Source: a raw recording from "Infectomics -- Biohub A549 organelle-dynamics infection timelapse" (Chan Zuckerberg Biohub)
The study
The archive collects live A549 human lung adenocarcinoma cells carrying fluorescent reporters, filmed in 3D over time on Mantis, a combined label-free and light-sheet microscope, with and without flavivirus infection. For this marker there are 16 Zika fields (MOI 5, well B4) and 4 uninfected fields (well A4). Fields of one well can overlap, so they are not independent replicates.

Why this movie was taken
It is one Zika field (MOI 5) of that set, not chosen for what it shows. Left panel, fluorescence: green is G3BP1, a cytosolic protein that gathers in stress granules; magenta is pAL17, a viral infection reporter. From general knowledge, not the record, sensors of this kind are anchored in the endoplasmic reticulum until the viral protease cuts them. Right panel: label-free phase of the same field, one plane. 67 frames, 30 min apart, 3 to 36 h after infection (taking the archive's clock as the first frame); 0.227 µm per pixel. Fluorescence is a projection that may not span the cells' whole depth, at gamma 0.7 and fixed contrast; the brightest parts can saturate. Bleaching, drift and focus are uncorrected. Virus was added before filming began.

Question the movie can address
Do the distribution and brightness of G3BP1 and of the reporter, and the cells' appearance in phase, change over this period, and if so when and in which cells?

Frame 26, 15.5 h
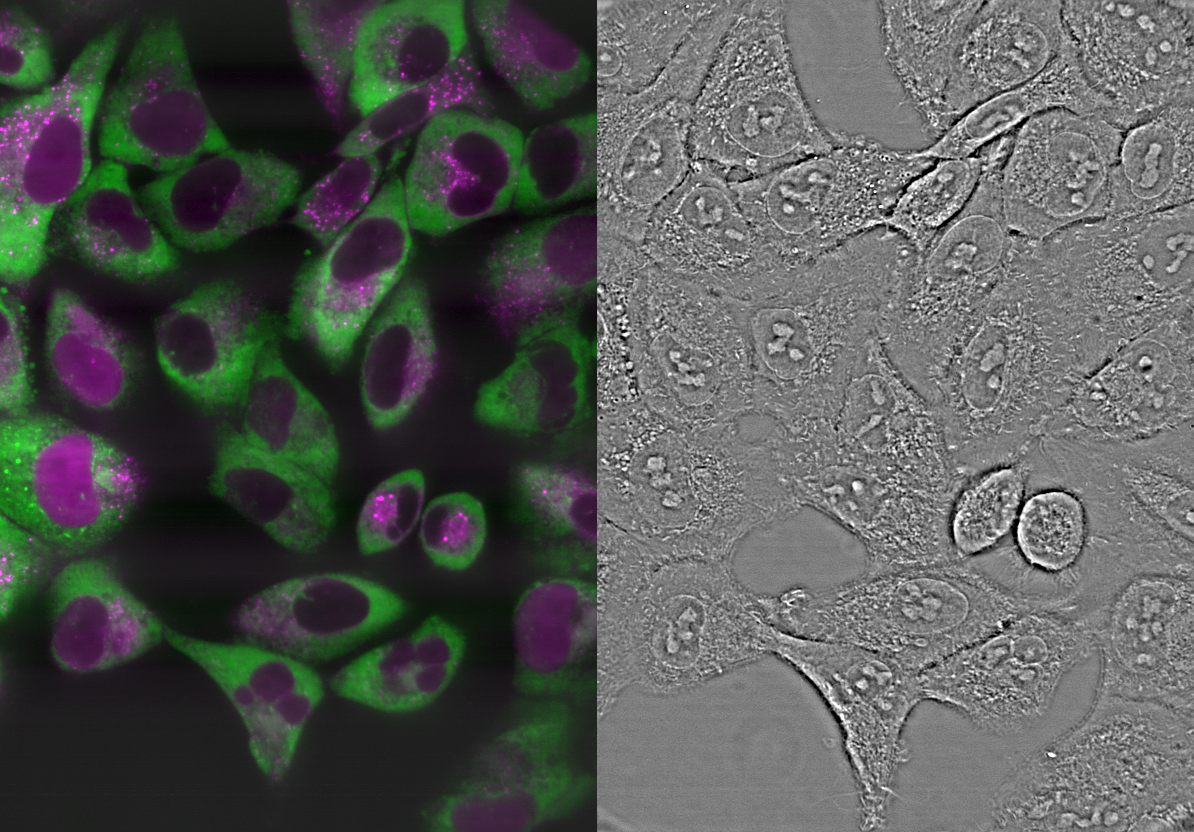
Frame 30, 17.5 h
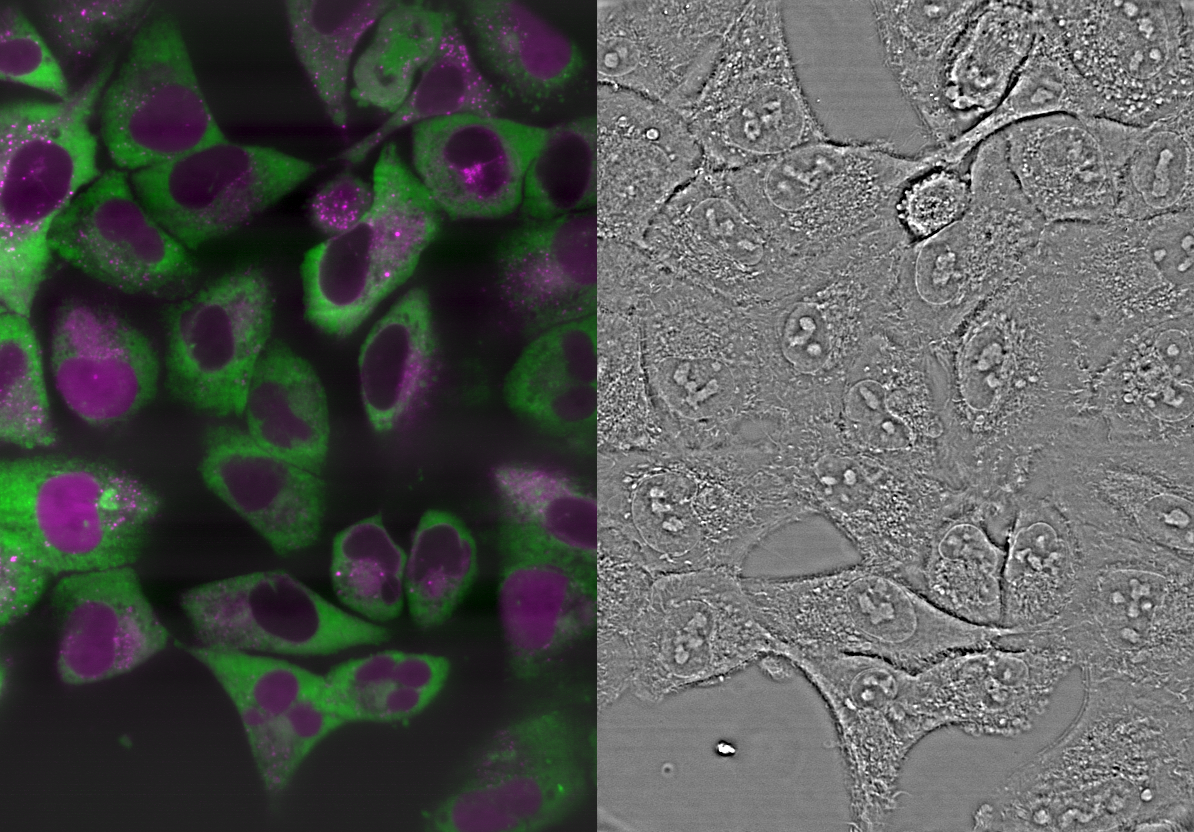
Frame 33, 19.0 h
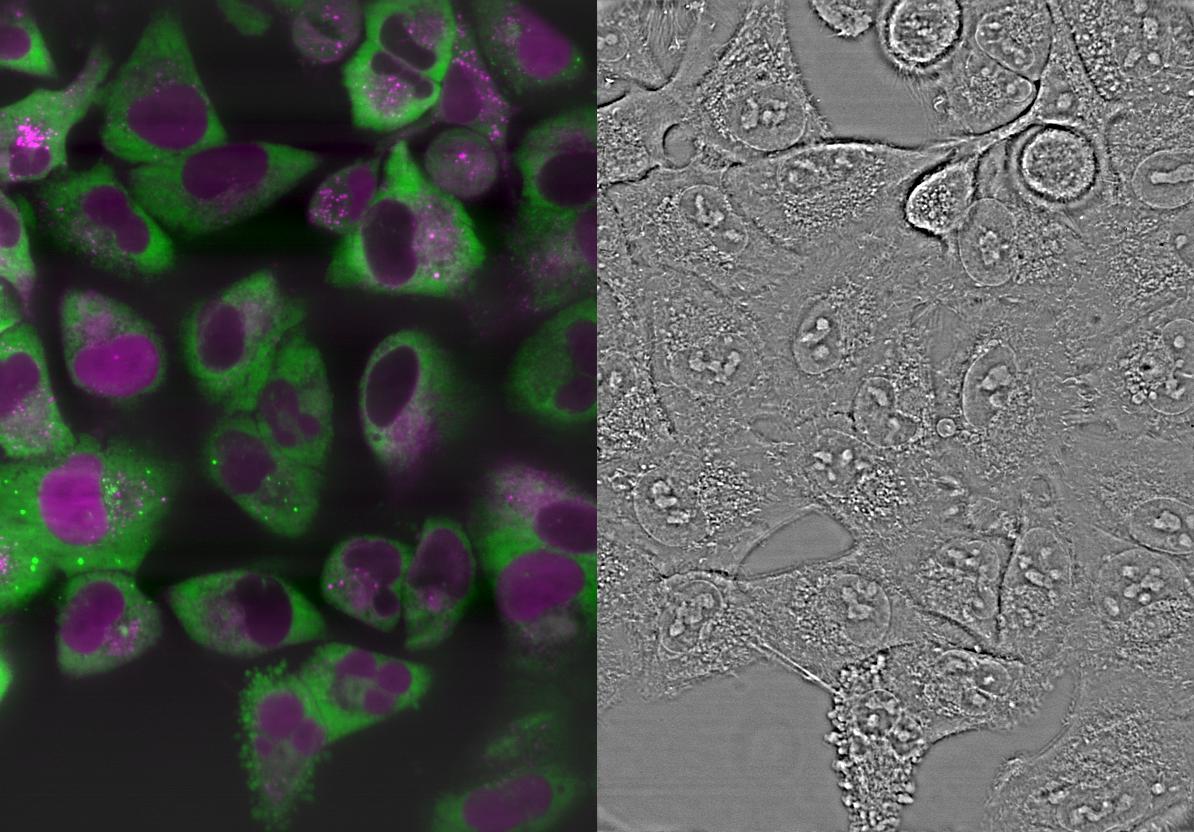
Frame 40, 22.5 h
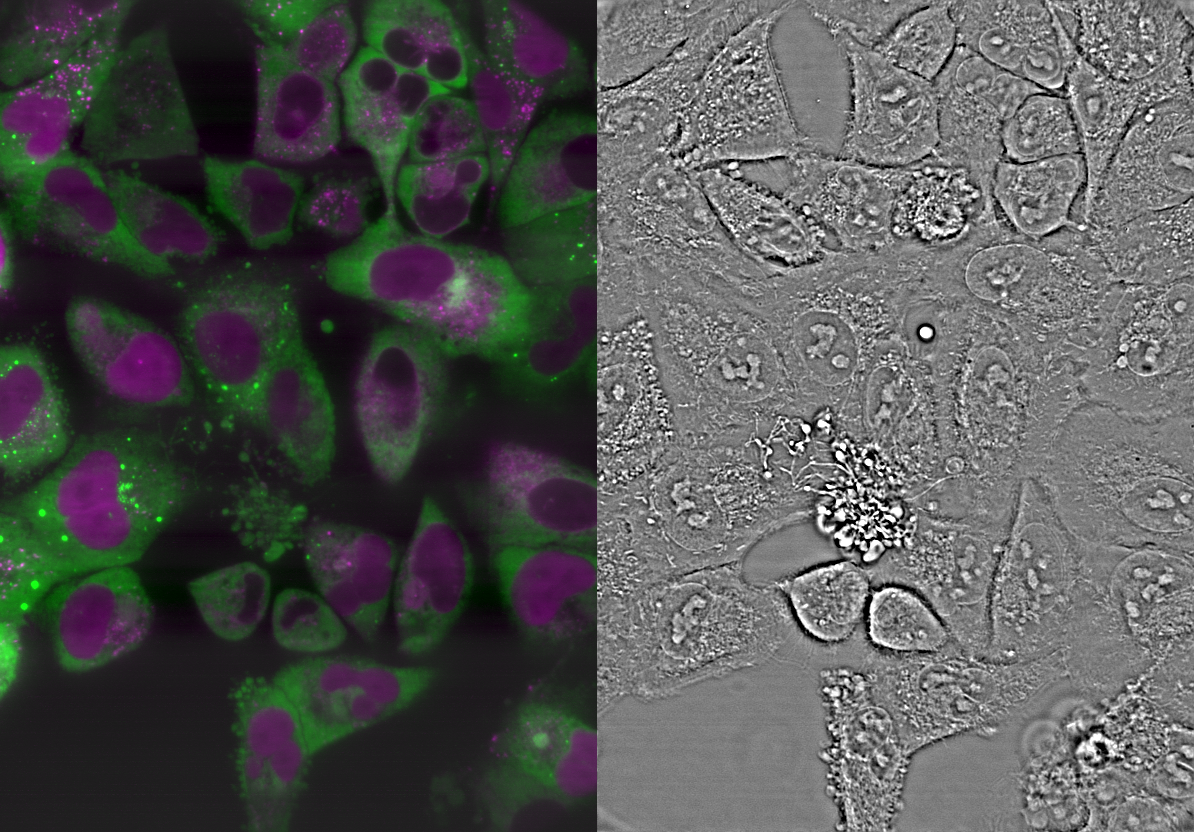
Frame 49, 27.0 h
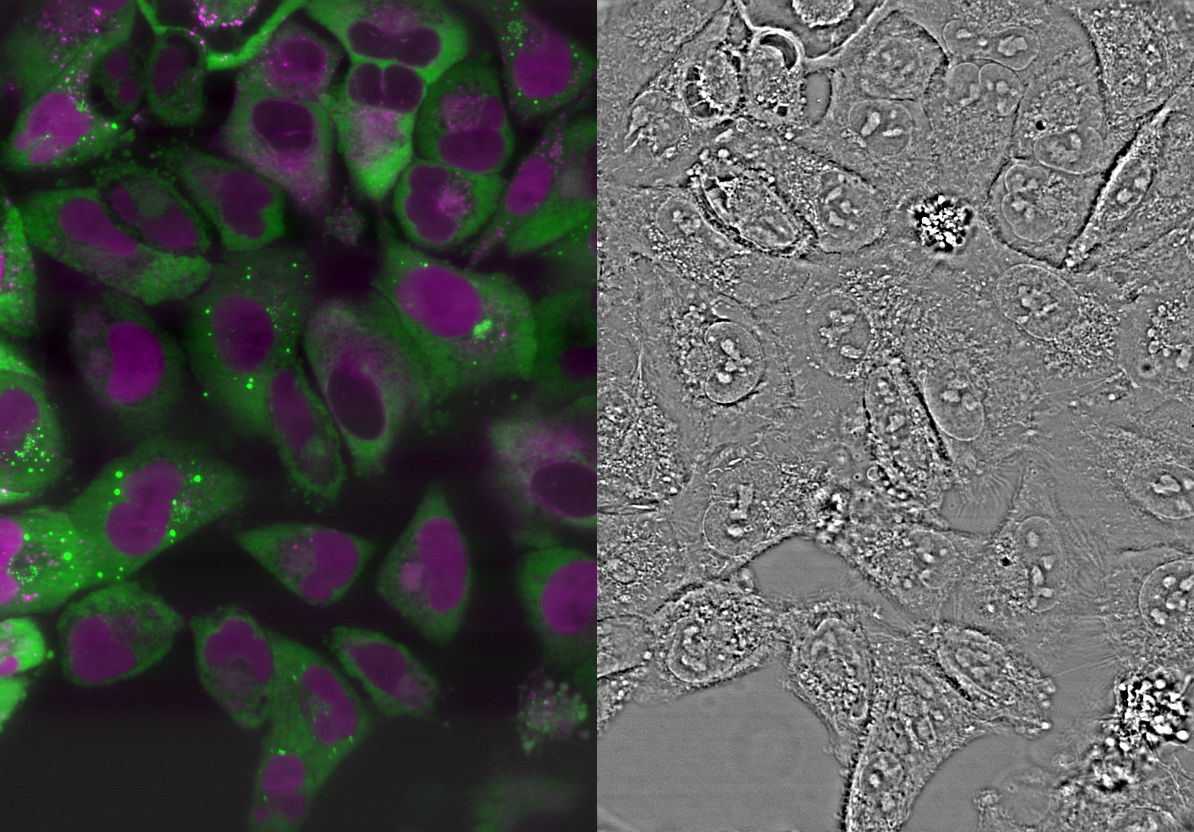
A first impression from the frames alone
A diffuse juxtanuclear G3BP1 patch that overlaps the reporter recurs in several cells, with slower and different kinetics from the scattered foci. Seen: the left-edge cell has a soft G3BP1 patch in its nuclear notch at 15.5-17.5 h that breaks into small spots. The G3BP1-rich cell gains a similar patch by about 20.5-22.5 h that condenses over several hours into a compact body persisting to 36 h. The multilobed top cell seems to gain a pale patch containing both G3BP1 and pAL17 from about 31 h. In contrast, foci fill the central cell's cytoplasm within one frame interval (31 to 31.5 h). Known: Zika replicates on perinuclear ER, and flaviviruses can relocate stress-granule proteins. Inference: there may be two assemblies, a switch-like stress granule and a slower replication-associated or viral-RNA-rich compartment that can seed a large body. Bulk spot counts would merge them.

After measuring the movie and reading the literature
Stress-granule protein gathers beside nucleus in Zika-infected cells
In some Zika-infected lung cells (8 were followed, chosen because they showed it) the stress-granule protein G3BP1 builds up in a patch beside the nucleus, where the virus is known from other work to make its replication site; whether the patch is that site, and whether it is separate from ordinary stress granules, was not tested.

What could not be tested comes first. No viral RNA, viral protein or ER marker was imaged, so neither the identity of the patch nor that of the foci is known. Evidence for two independent assemblies is thin and partly contrary.

The patch itself is real in two of the three named cells. In the left-edge cell G3BP1 fills the nuclear notch from about 15.5 h, reaches nearly four times the cytoplasm and becomes a spot cluster. In the G3BP1-rich cell it rises from no enrichment at 19.5 h to threefold at 22.5 h and condenses into a partly saturated body lasting to 36 h. The multilobed cell is weak: its reporter is equally concentrated there, and thickness may explain it. Central-cell foci do appear within one interval, 1 to 32.

Patches are visible in 3 of 3 further Zika fields and not in 2 of 2 uninfected fields by unblinded inspection. The detector does not settle this, and there is one well per condition. Of eight cells followed, chosen for having a patch, three became granular, two compact, two stayed largely diffuse and one was unclear.

Kinetics do not separate patch from foci cleanly. One patch forms in 1.5 h. In the only cell where foci were counted through repeated waves, field 000000, the patch outlasted the second wave and then grew to almost threefold, but its faint precursor vanished after the first wave (1.03 at 23 h). In two cells the patch roughened about when foci appeared or returned. Both point to possible coupling.

The fluorescence is a projection that may miss part of the cell's depth. It is unlikely to create ratios of 3-7 lasting hours beside the nucleus, but it could produce the weak third case. It may contribute to foci seeming to come and go, since the reporter ratio also shifts during both bursts. Gamma was removed, but saturation limits the brightest ratios.

The best inference is G3BP1 recruitment to the Zika replication compartment, which lies beside the nucleus. G3BP1 at Zika replication sites is already published in fixed Huh7 cells (PMC6613768). An aggresome-like body and RNase L bodies remain open. What is left as new is a live description: timing in individual cells and the patch's different fates. Cause and mechanism are untested. The record has no paper.

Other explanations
1. Aggresome-like body at the MTOC (0.35 for the compact bodies; not exclusive of RC). For: Zika replication vesicles in A549 cluster there with aggresome features (PMC13288479). Untested.
2. Same assembly as the foci, merely concentrated by the nucleus (0.25). For: 3 of 8 patches end as foci-like spots, and texture rises with foci onset in 2 of 2 cells examined. Against: in the one counted cell the patch outlasts the second loss of foci.
3. Thickness, focus or partial-depth projection. Unlikely for the strong patches (ratios 3-7, lasting hours, reporter ratio only 1.2-2), under 0.1; plausible for the multilobed cell (0.4). It may also contribute to foci bursts: in 000000 the reporter ratio rises during both bursts (1.5 to 2.2-2.6; 1.2 to 2.1-2.7), so a shift of depth or shape accompanies them. Gradual decline over 2-3 frames favours real dissolution but does not exclude it.
4. Channel bleed-through (under 0.05): bright magenta puncta and nuclei are not green.
5. Scattered round foci, or granular patches, are RNase L bodies or condensed viral RNA (0.4). WT A549 mainly form RLBs after dsRNA (PMC7008361; PMC10830107). Untested.
6. Late generic stress or phototoxicity (0.1): not seen in controls, but one control well.

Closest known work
Nearest: PMC6613768 (passages opened). Zika in Huh7, MOI 5, fixed at 1 day: G3BP1 diffuse in mock, strongly colocalised with dsRNA, partly with NS5, and in isolated replication complexes. Same: virus, MOI, G3BP1 relocation. Differs: fixed, no time course, other cell line. Left as new: the live time course and fates only.
PMC10830107 (passages opened): G3BP1 condenses Zika/WNV RNA, correlating with disrupted replication organelles; not this time course.
PMC13288479 (passages opened): A549, Zika/WNV vesicles cluster at the MTOC as aggresome-like bodies; G3BP1 shown for WNV stress granules, no recruitment to the cluster in passages read.
PMC10754076 (passages opened): live imaging of ER converging on a perinuclear main RC; no G3BP passage returned.
PMC13517270 (passages opened): toroidal juxtanuclear RC; no G3BP passage returned.
PMC7008361 (passages opened): live RLBs in A549 after poly(I:C), not virus.
PMC13387004 (abstract only): HCV, G3BP1 at lipid-droplet rings while SGs can still assemble; closest analogue of two pools.
PMC12282152 (abstract only): arterivirus recruits G3BP1 to replication sites without SGs.

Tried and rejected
Detector 1, dominated by rims in all fields, rejected. A check returned no output. Detector 3, poor separation, misses visible patches in 000000; a guide only.
My own first claim, that the patch persists while foci cycle twice, is withdrawn: at the first cycle the patch was barely present and fell to 1.03.
Texture as a general sign of diffuse-to-granular change is rejected: 000000 stays at 0.04-0.09 (0.11 once); the 000002 cell is already 0.20-0.21 before the patch, drops to 0.13 at the peak, then 0.16-0.22; the G3BP1-rich cell rises to 0.22 then falls to 0.12. Only the left-edge cell shows a sustained rise.
'Always slower than foci' rejected (000002). Ratios before a patch exists follow ordinary bright peaks (up to 1.6 in the G3BP1-rich cell at 16.5 h). 000002 foci counts may include neighbours and blebs, and its reporter test failed (NaN). Not run because the call budget was used: foci counts through time in the other cells, blinded patch counts in controls, a focus/depth test.

